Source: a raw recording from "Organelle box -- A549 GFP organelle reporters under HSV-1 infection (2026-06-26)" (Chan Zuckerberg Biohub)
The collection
Live A549 human lung adenocarcinoma cells, each well carrying one GFP-tagged organelle marker, are filmed uninfected or with mCherry-tagged herpes simplex virus 1 (HSV-1) at MOI 3, on a spinning-disk confocal. For this marker there are 32 infected fields (wells B3, C3) and 9 uninfected fields (well A3).

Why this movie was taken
It is one infected field, from well C3, not chosen for what it shows. Top left: GFP-tagged SLC3A2, a plasma membrane marker, as a maximum projection that may not span the cells' whole depth. Top right: label-free phase, reconstructed from brightfield, one plane. Bottom left: the virus's mCherry, which fills infected cells, one plane. Bottom right: Hoechst (DNA), one plane. Seven frames, at 0, 3, 6, 9, 12, 15 and 18 h after virus was added; 0.352 µm per pixel. Fluorescence is reduced in size and shown with gamma 0.7 at fixed contrast, so the brightest parts can saturate. Bleaching, drift and focus are not corrected. Cells can move, divide or detach unseen between frames, and fields of one well may overlap.

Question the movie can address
Do the plasma membrane marker, cell shape, viral mCherry and DNA stain change over 18 h after virus is added, and if so when and in which cells?

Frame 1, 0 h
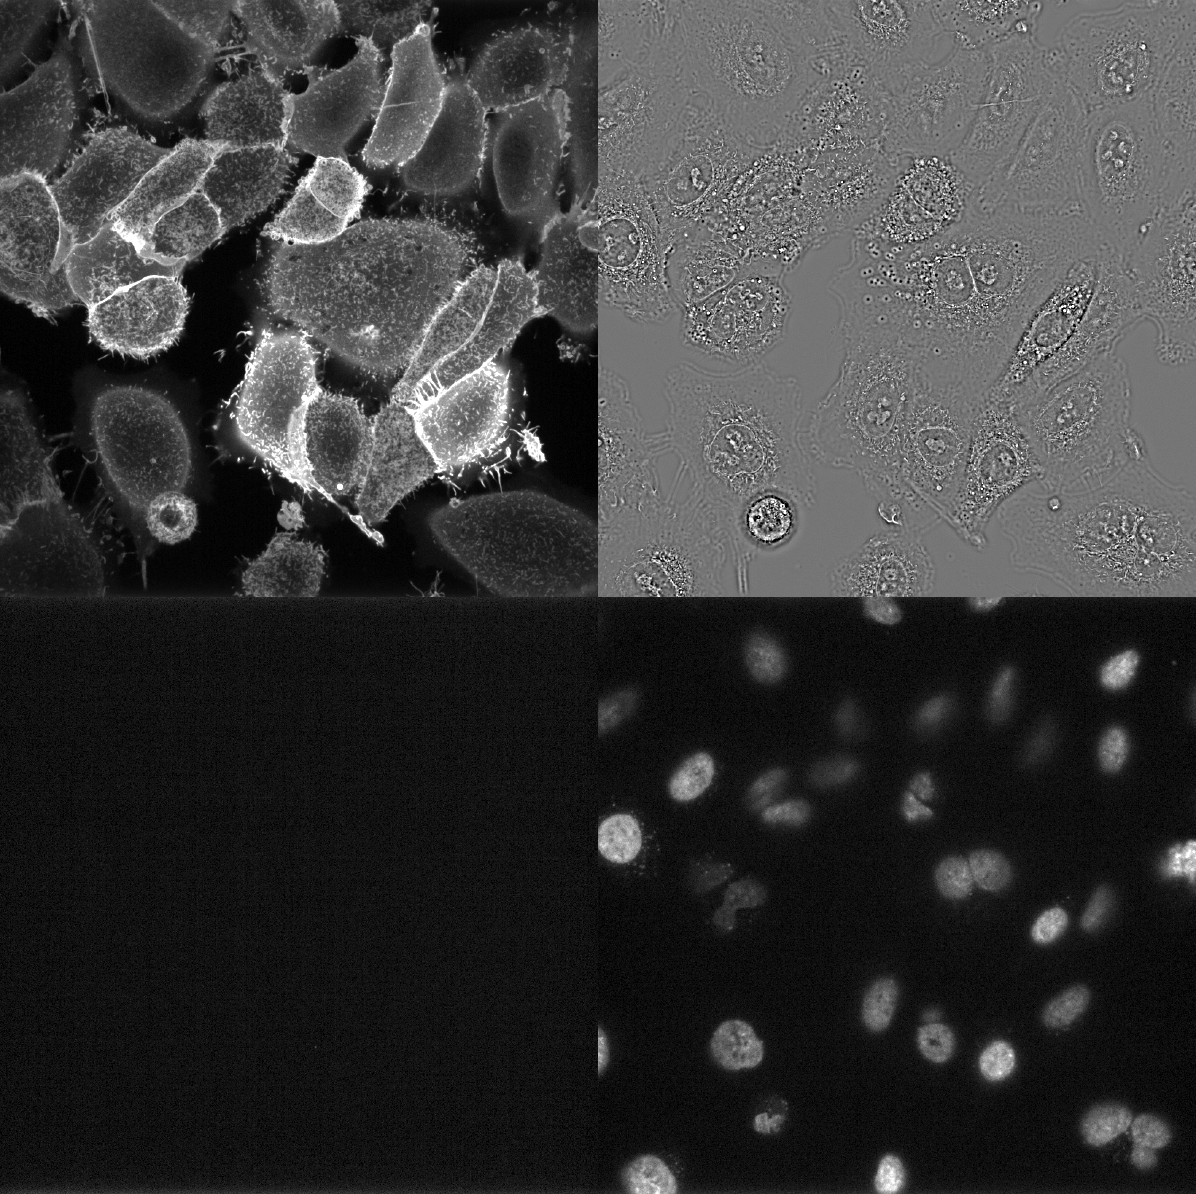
These A549 cells, a lung epithelial tumour line, are still in their uninfected state, so this frame is the baseline. GFP-tagged SLC3A2 (CD98 heavy chain) reports the plasma membrane. In other work this glycoprotein partners with light chains such as LAT1 to exchange amino acids and also associates with integrins. Here it outlines cell-cell contacts and fills short surface protrusions, probably microvilli, plus spikes and retraction fibres at free edges. Neighbours differ several-fold in brightness, probably through unequal expression, so each cell must be compared with itself.

Most cells are spread and attached, in patches with open gaps. Their nuclei show prominent nucleoli in phase and textured Hoechst staining. The culture is already varied: one broad, flat cell appears binucleate, some nuclei are lobed, and a small rounded cell holds compact, irregular DNA. It may be dying or dividing, but virus added at this moment is an unlikely cause.

HSV-1 is known to fuse with host membranes, send its genome to the nucleus and take over transcription and DNA replication there. No cell shows viral mCherry yet, as expected before viral genes are expressed. At MOI 3 most cells should nominally receive virus, and the film asks when reporter, membrane, shape and DNA change.

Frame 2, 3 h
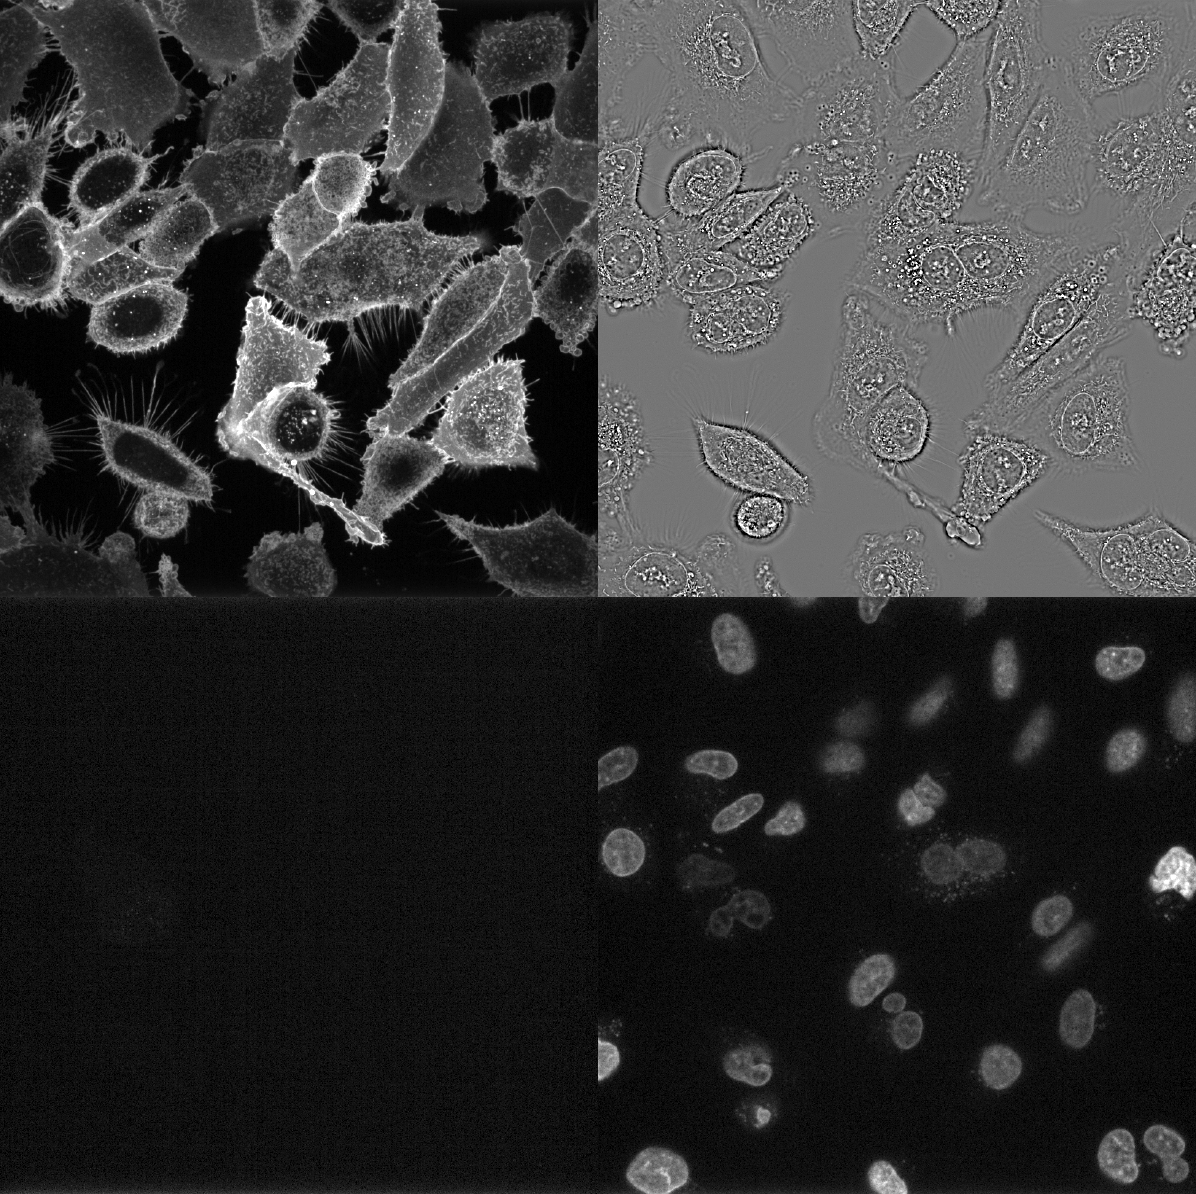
Many cells have pulled in their edges while staying attached, so gaps between them have widened and the area lined by SLC3A2 has dropped from about 83% to 73% of the field. The broad binucleate cell has narrowed and the flat cell beside the small round one is now a spindle. Both trail long SLC3A2-lined threads, probably retraction fibres still anchored where the cell used to spread. Three uninfected fields gained covered area over these 3 h, so the ordinary course of the culture does not explain this. Early HSV-1 action is possible, but a field from another infected well showed no net shrinkage yet, and handling may differ between wells.

Several cells now show bright SLC3A2 puncta over the cell body, perhaps endocytosed marker. The dark centres probably mean that the projection misses the tops of thicker cells, not that membrane is lost.

Viral gene expression is just becoming detectable: two touching cells in the left-hand cluster carry very faint mCherry, clearest in the one with the dim, lobed nucleus, which also holds a few puncta. All others remain at background. That lobed nucleus and one nucleus of the binucleate cell already show stronger DNA rims than uninfected nuclei do, a first hint of chromatin moving outward. Most nuclei keep textured chromatin. The small round cell still holds a compact DNA clump and has not divided; it may be dying or simply poorly spread.

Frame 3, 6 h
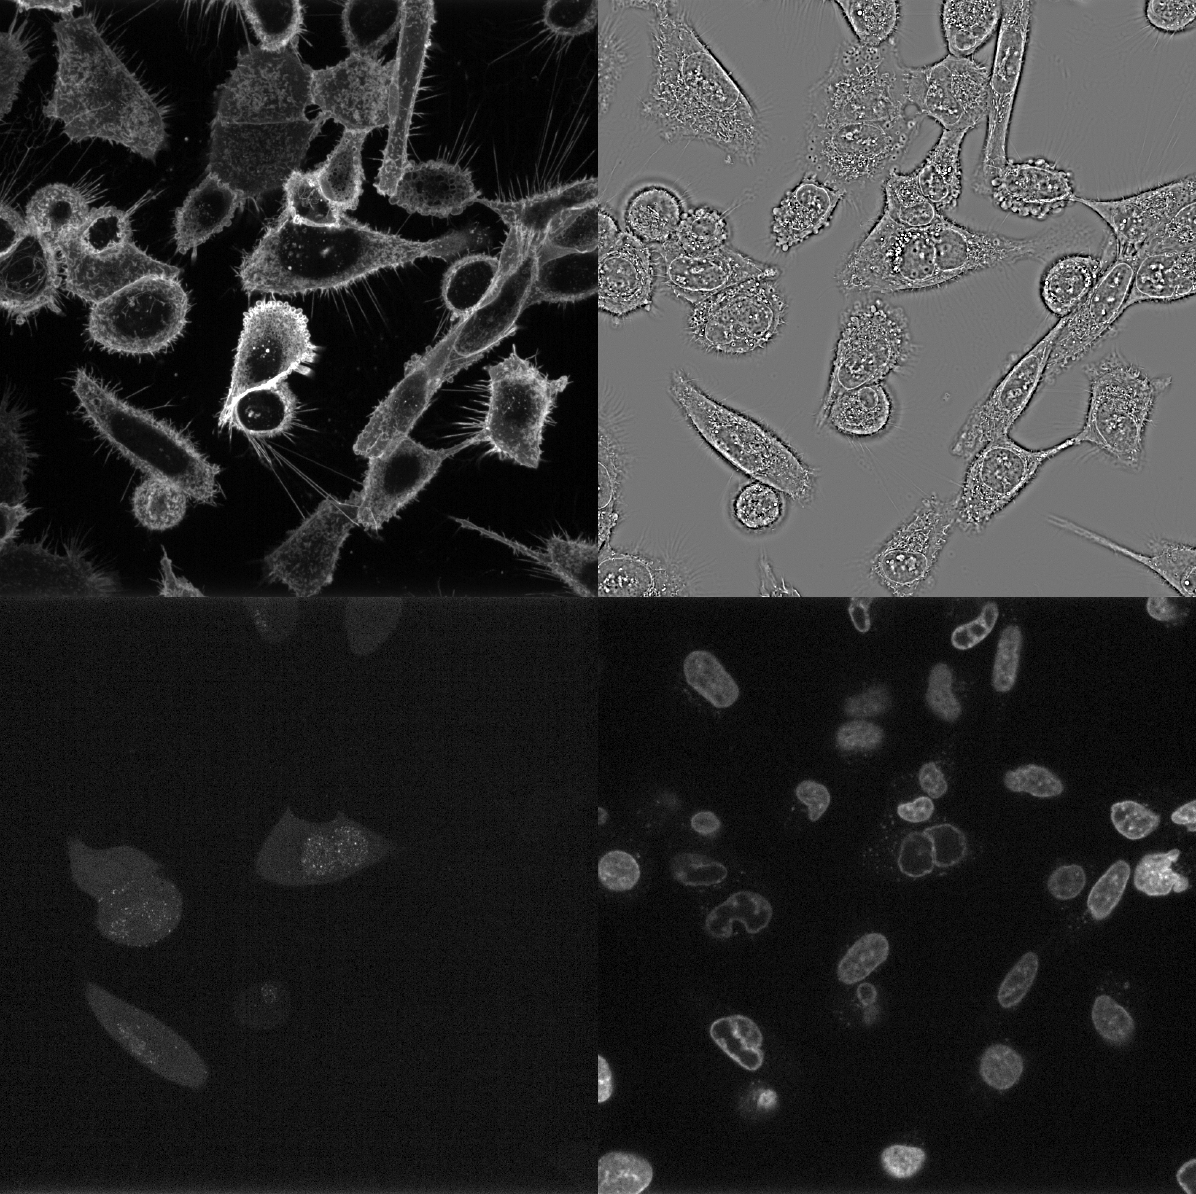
HSV-1 gene expression is now plain: about seven cells carry viral mCherry, dim but filling the cell. They include the binucleate cell, the spindle beside the small round clump-bearing cell, and the two touching cells in the left-hand cluster. Several also hold fine mCherry puncta, and in the binucleate cell, the spindle and the smaller cell of the central pair these sit mainly over the nucleus. That suggests a viral product gathering at nuclear sites, though the film does not say which.

Most of these cells have also reorganized their DNA. Hoechst has cleared from much of the nuclear interior and collected at the rim, most clearly in the spindle and in the binucleate and lobed nuclei. In other work, growth of viral replication compartments and displacement of chromatin to the nuclear edge proceed together (PMC6832731). They are probably doing so here, though the viral genomes are not labelled. Most mCherry-negative nuclei stay filled and textured, so they may be lagging or uninfected.

Retraction deepens across the field, with SLC3A2-lined area down to about half, while uninfected fields keep spreading. One bright negative cell has withdrawn its long tail, leaving SLC3A2-lined threads, and carries bleb-like rings at its edge. Contraction thus includes cells with no detectable reporter: they may be infected but not yet expressing it, or responding to infected neighbours or the inoculum.

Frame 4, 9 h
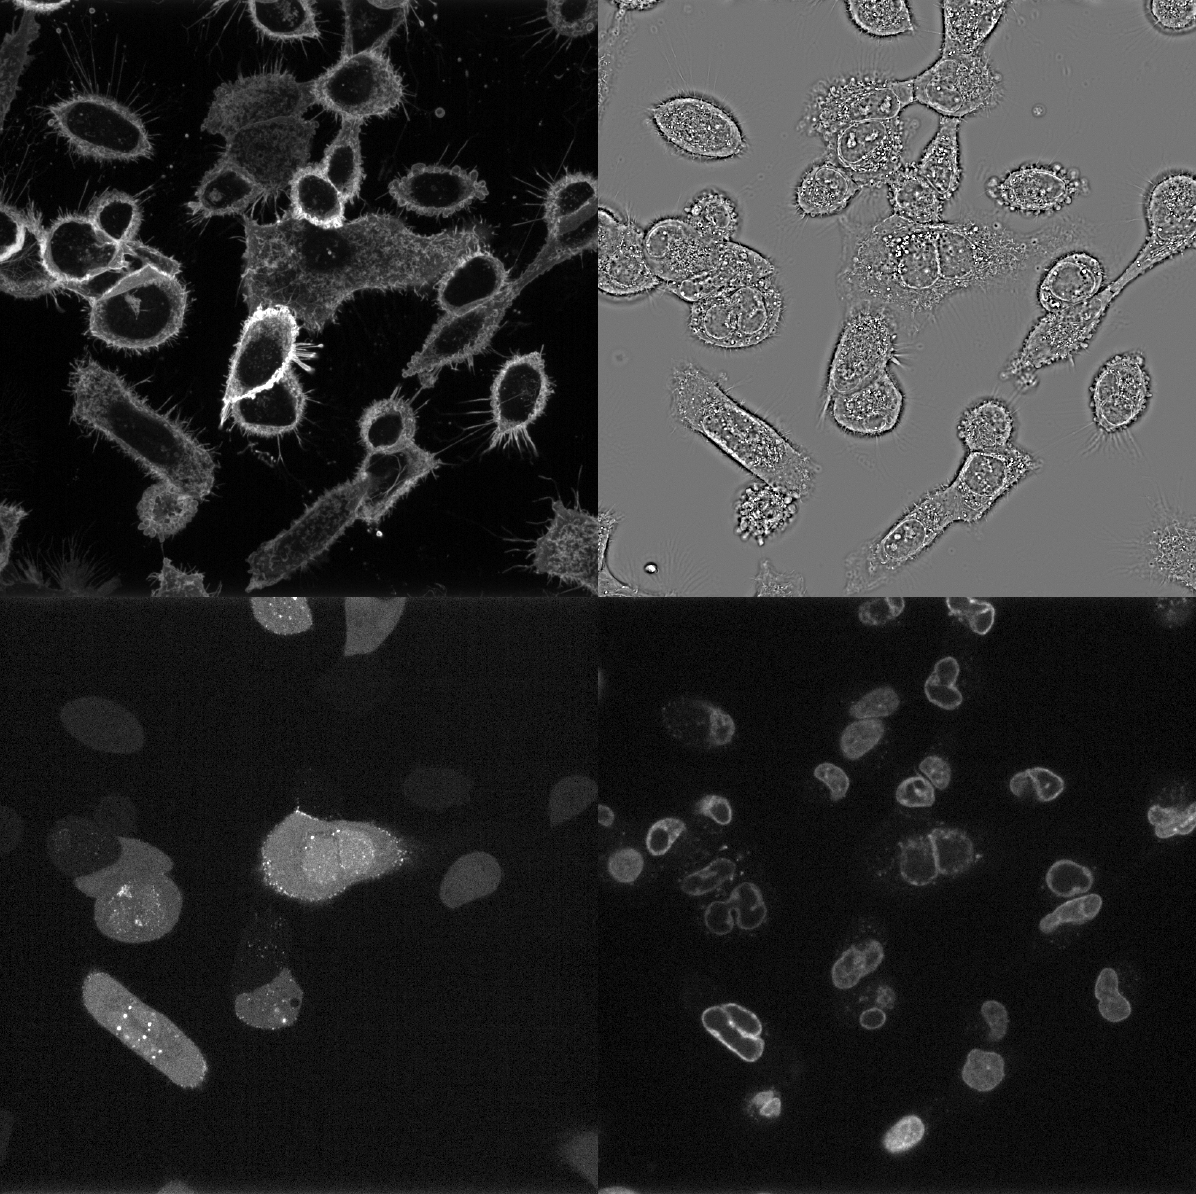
Infection is advancing in the early expressers and appearing in neighbours that lagged; about two thirds of nuclei now lie in mCherry-positive cells. The binucleate cell and the spindle contain much more mCherry, with bright puncta of uncertain identity. Dim reporter has newly appeared in several cells, including a lone spread cell that has drawn into a smooth oval, the blebbing cell near the chain, and the bright SLC3A2 cell of the central pair, which also holds puncta. Many new positives have DNA at the nuclear rim or in a displaced clump, and about half of all nuclei are now clearly rim-stained, a pattern uninfected fields do not show. This supports the earlier guess that some negative cells were lagging, and the link to replication compartments remains probable.

High reporter does not mean rounding: the binucleate cell has spread into a broad, flat sheet and the spindle has widened, perhaps through renewed adhesion. Meanwhile a negative polygonal cell near the chain has rounded into an oval, and the chain itself has come apart.

SLC3A2 still lines infected surfaces but is dimming: over the binucleate cell's flat sheet it is clearly weaker than at 6 h, when it was near its starting level. Spreading may thin it, and less new synthesis or internalization could add to this. The clump-bearing cell stays negative and blebs heavily, perhaps dying or contracting its cortex. The lower group stays negative, with filled nuclei.

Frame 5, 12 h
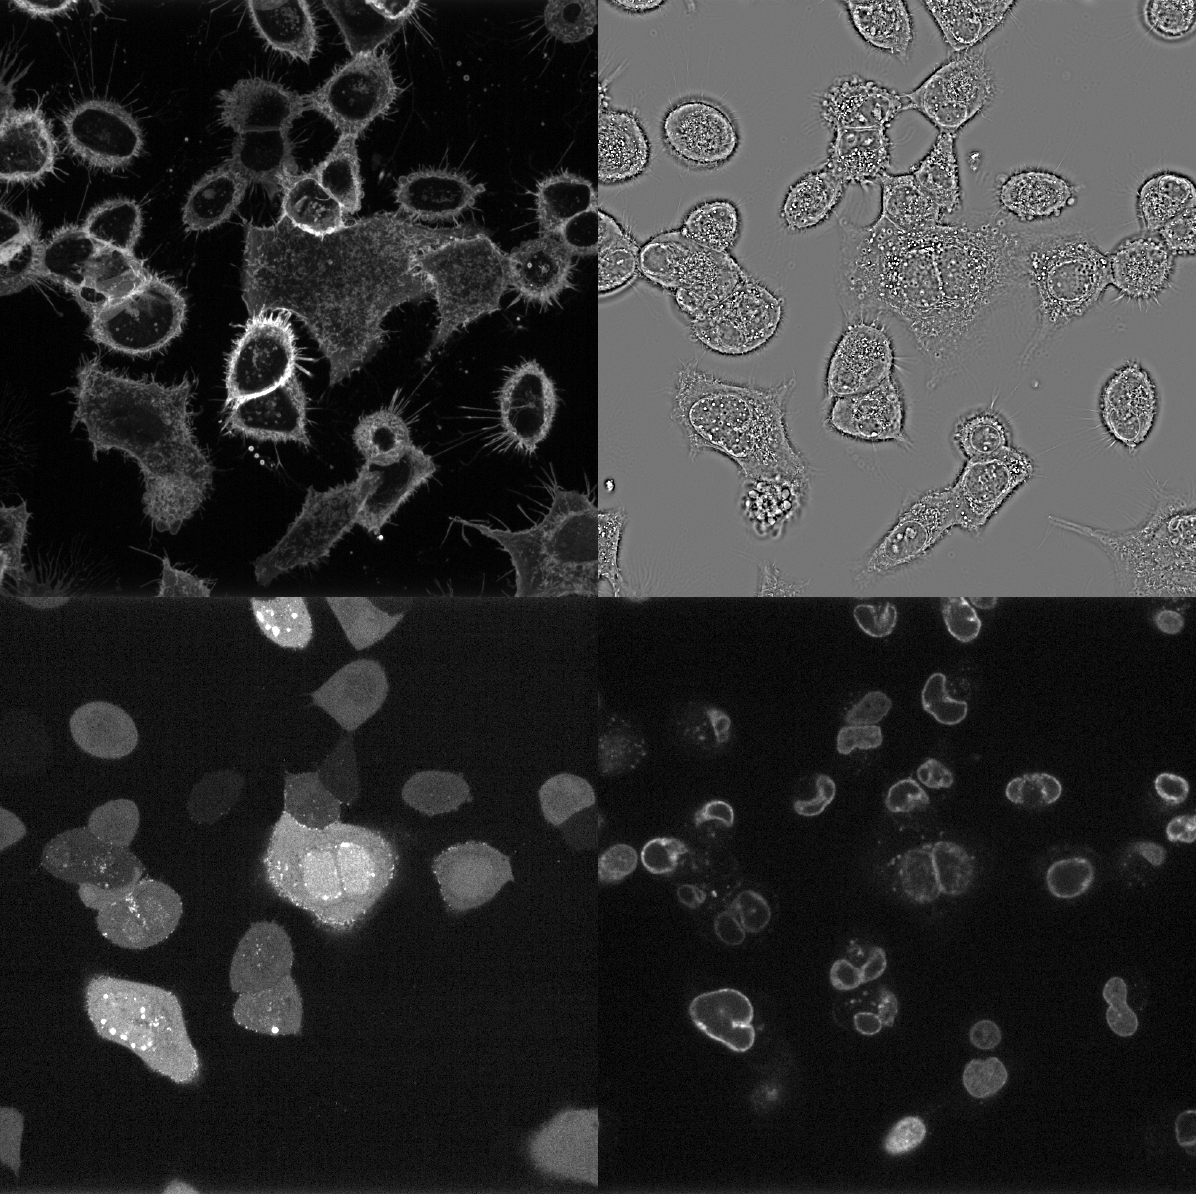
Infection is now spreading through most of the field, and strong nuclear change can come while the reporter is still faint. The upper chain cell already had DNA at its nuclear rim at 9 h, when its mCherry was barely above background, and only now fills clearly; smaller cells below it follow more dimly. Chromatin displacement, probably by replication compartments, can thus be well advanced before the reporter is obvious, so a nearly dark cell is not necessarily uninfected. The bright SLC3A2 cell of the central pair, dim at 9 h, now fills strongly, its DNA in ring-like lobes.

The binucleate cell brightens further, with mCherry higher in both nuclei than in its cytoplasm, perhaps through nuclear retention. The former spindle has flattened into a broad polygon with an enlarged, rim-stained nucleus. An infected cell beside the binucleate cell, a compact oval at 9 h, has respread too, while its elongated negative neighbour appears to have rounded instead.

SLC3A2 persists on infected surfaces but keeps fading; over the flat binucleate cell it is now roughly a third of its 0 h level, where cell thickness is a poor explanation. The lower group and upper dim pair remain negative with mostly filled nuclei. The clump-bearing cell still blebs, and its Hoechst is faint and blurred, probably because its DNA lies out of the focal plane.

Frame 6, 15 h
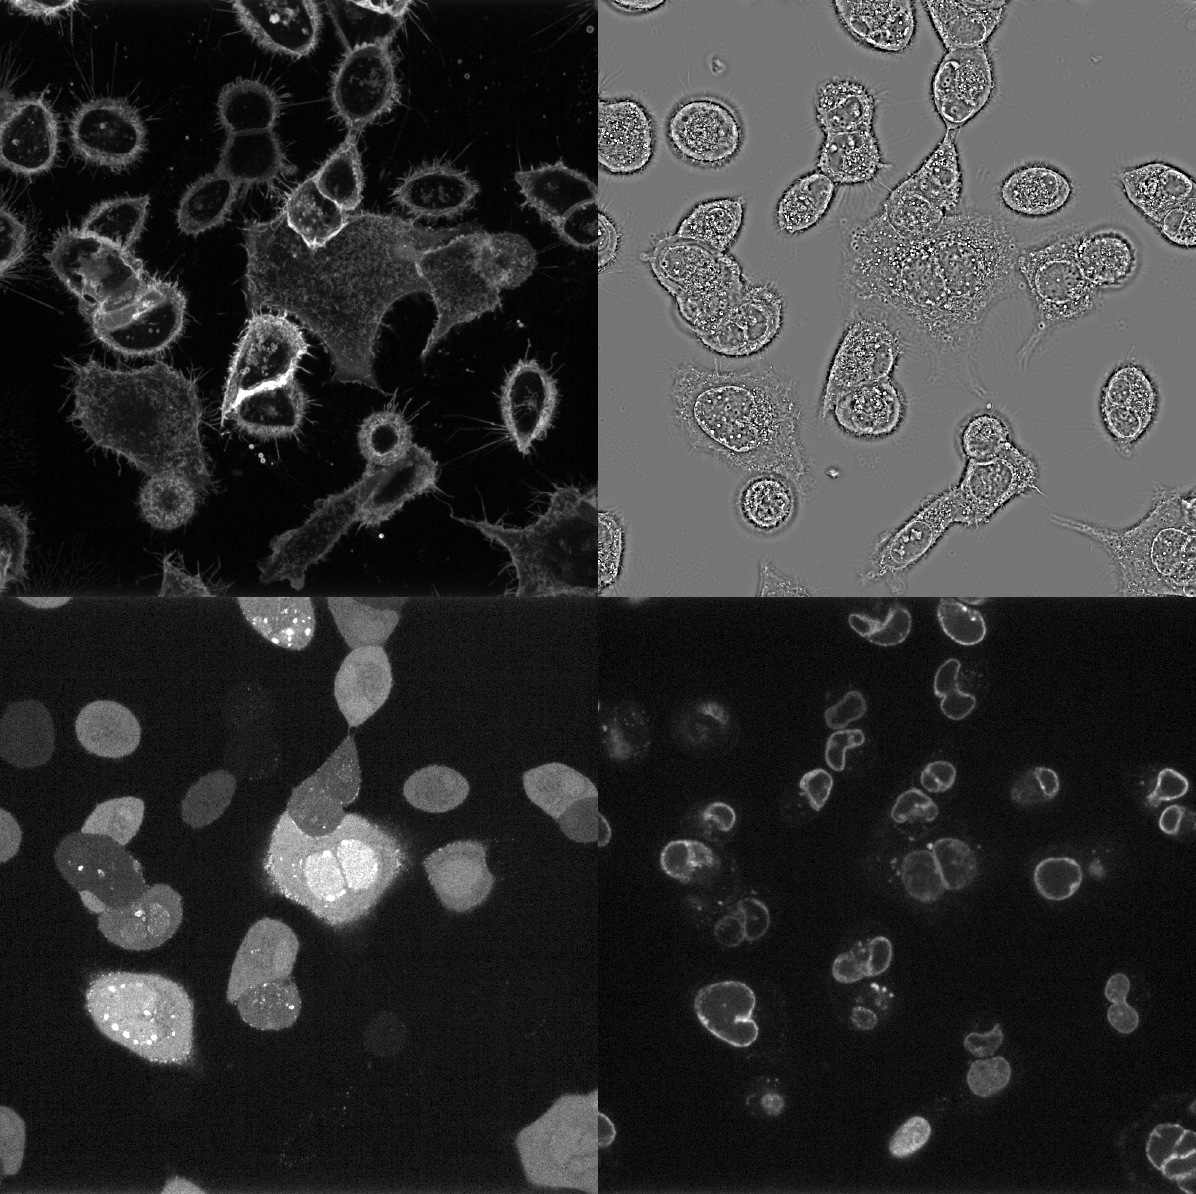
Infection is now reaching most of the late cells. The upper dim pair had mostly filled nuclei at 12 h; both are now bent, with DNA at their rims, and mCherry has risen just above background in the same interval. In the lower group, the small round cell's DNA has become a rim-stained crescent as faint reporter appears, whereas its two neighbours and the nearby bilobed cell keep filled, dark nuclei. The rounded neighbour of the flat infected polygon also lacks filling reporter. Fine mCherry specks now dot parts of the outlines of some of these negatives, perhaps attached virus released by neighbours, or debris. Replication compartments probably drive the chromatin displacement, and late entry, slow infection or spread from neighbours could explain the delay.

Early expressers change less: the binucleate cell stays broad, with mCherry concentrated in its nuclei. The upper chain cell brightens, and its bent, rim-stained nucleus pinches into two lobes. SLC3A2 still lines infected cells, with more spots over several cell bodies, perhaps endocytosed marker, while the surface signal on the flat binucleate cell stays low.

The clump-bearing cell has stopped blebbing and become smooth and round, with a small DNA clump in view. Recovery from blebbing argues against simple death.

